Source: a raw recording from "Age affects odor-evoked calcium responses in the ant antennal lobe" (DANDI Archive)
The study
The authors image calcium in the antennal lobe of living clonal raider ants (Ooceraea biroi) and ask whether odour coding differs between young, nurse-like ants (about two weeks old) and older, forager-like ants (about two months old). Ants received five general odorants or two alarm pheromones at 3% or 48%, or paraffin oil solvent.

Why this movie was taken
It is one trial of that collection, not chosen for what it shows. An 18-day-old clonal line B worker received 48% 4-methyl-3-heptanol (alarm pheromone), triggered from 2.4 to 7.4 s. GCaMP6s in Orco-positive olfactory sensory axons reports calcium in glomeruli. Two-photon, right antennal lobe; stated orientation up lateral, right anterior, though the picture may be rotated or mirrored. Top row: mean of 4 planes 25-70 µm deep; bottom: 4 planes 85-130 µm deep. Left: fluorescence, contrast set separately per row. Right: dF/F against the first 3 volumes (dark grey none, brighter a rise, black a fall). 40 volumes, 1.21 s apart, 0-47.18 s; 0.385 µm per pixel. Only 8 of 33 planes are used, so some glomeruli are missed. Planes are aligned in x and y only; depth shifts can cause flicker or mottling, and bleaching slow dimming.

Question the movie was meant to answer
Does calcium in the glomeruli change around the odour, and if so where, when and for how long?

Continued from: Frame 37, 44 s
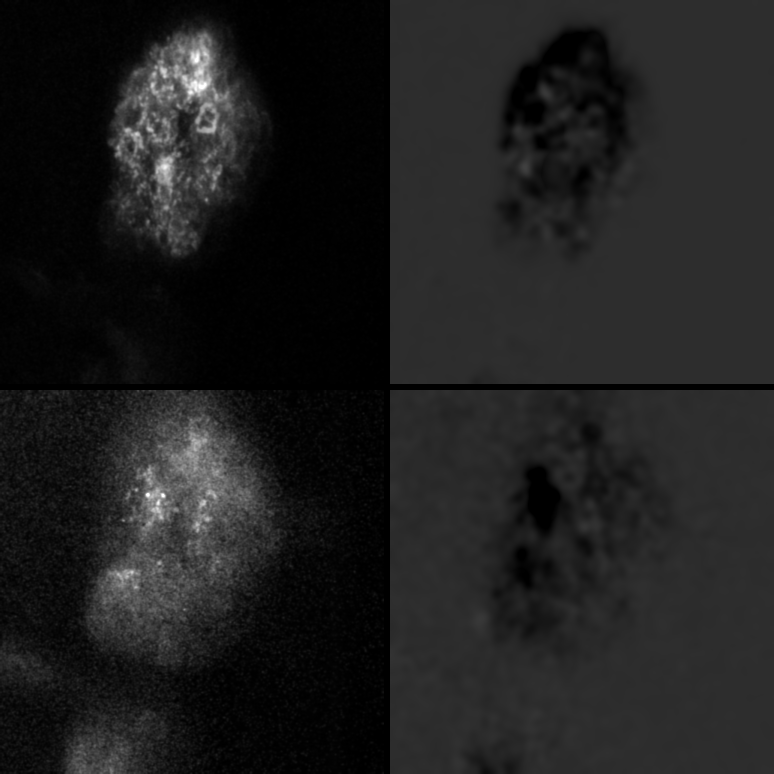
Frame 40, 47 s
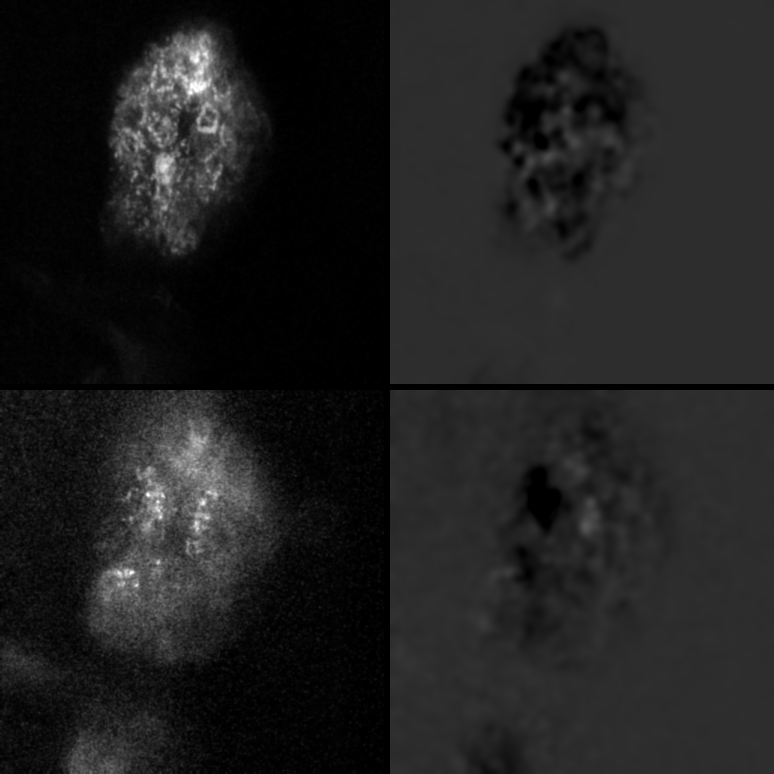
The antennal lobe ends the trial without a renewed pheromone response, and its glomeruli slide back through the focal planes over about three volumes. In the shallow lobe, the merged fall breaks into a fine mottle while the open rings along the margin close into a denser mesh. In the deep lobe, the chain of puncta and tiny ring sharpen by 47 s as their rise returns. The faint rise near the upper cluster also reappears with this shift, so refocusing now looks likelier than residual calcium.

The compact fall at the granular cluster stays deep throughout, so part of the displacement or bleaching has not reversed; lasting inhibition is possible but unsupported.

Neither stronger responding patch rises again almost 40 s after the valve closed, consistent with sensory axons back near resting calcium. The third patch's site stays faintly raised, too weakly to separate lingering calcium from a displaced edge. In these planes, the trial shows sparse deep recruitment: one convincing glomerulus-sized patch, a weaker second and a possible third. The first two start late, last about 20 s and then fade.

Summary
Olfactory sensory axons carry odour-driven spikes from the antenna into the antennal lobe's glomeruli. Calcium entering their terminals brightens GCaMP6s, so the movie reports sensory input rather than the output of projection neurons. From 0 to 5 s, the axons show only mottled change, although the pheromone valve has been open since 2.4 s. By 8 s, just after it closes, calcium rises in a compact patch about 10 µm across at the lobe's margin in the deep planes. A weaker second patch emerges by 10 s and a fainter third by 11 s. The strongest slips from about 23 s, halves by 25-27 s and is near baseline by 34 s; the second fades at 27-31 s. This fits axons firing while pheromone lingers at the antenna, then terminals clearing calcium as it leaves, although adaptation or slow receptor shut-off could contribute. The shallow axons never respond convincingly. Their falls, and the abrupt changes in glomerular outline around 36 and 44 s, probably reflect depth shifts plus bleaching. No response returns by 47 s.

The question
Calcium does change around the odour, but the movie answers only partly. One deep glomerulus-sized patch responds convincingly, a second probably does, and a third, at the opposite margin, possibly does. They are absent at 5 s, present by 8-11 s and sustained at 22 s. The first two fade by 25-31 s and are nearly gone by 34 s, so their response lasts about 20-25 s, mostly after the valve closed. The third declines less and its end is blurred by movement of the lobe's edge. A second trial of this ant with the same pheromone raises patches at matching places after a similar delay, the third only faintly, whereas its ethanol trial does not. That supports an odour-evoked response, but without a solvent trial it does not prove pheromone specificity. Missing planes could hide other responders, motion obscures small rises or true inhibition, and one trial cannot compare ages.

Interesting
1. The strongest patch does not outlast the weaker ones: it halves by 25-27 s, the second by about 27-29 s and the third later still. In this ant's second trial the second patch also appears to outlast the strongest. Shared pheromone clearance may set the overall duration, while receptor adaptation or sensitivity staggers the endings. Confidence: low to moderate, because movement distorts weak patches. Test by measuring vapour at the antenna, changing pulse length and dose, and recording sensory neuron spikes.

2. Tissue beyond the lobe rises by 8 s and fades with the strongest patch, and it rises again in this ant's second pheromone trial but not its ethanol trial. It lies on what should be the medial side, so it may be a glomerulus in the opposite lobe, driven by the other antenna. Confidence: moderate that it responds, low to moderate on identity. Test by imaging both lobes together and covering one antenna.

3. The deep granular cluster loses brightness, and its compact fall, small at 22 s, has grown about fourfold by 36 s and persists at 47 s. The same cluster also darkens in this ant's ethanol trial, so the fall is not specific to the pheromone. The granules may be autofluorescent and bleaching, or leaving focus; inhibited axons are less likely. Confidence: moderate that it is not a pheromone response, low on the cause. Test with ants lacking GCaMP, solvent trials and depth-corrected imaging.

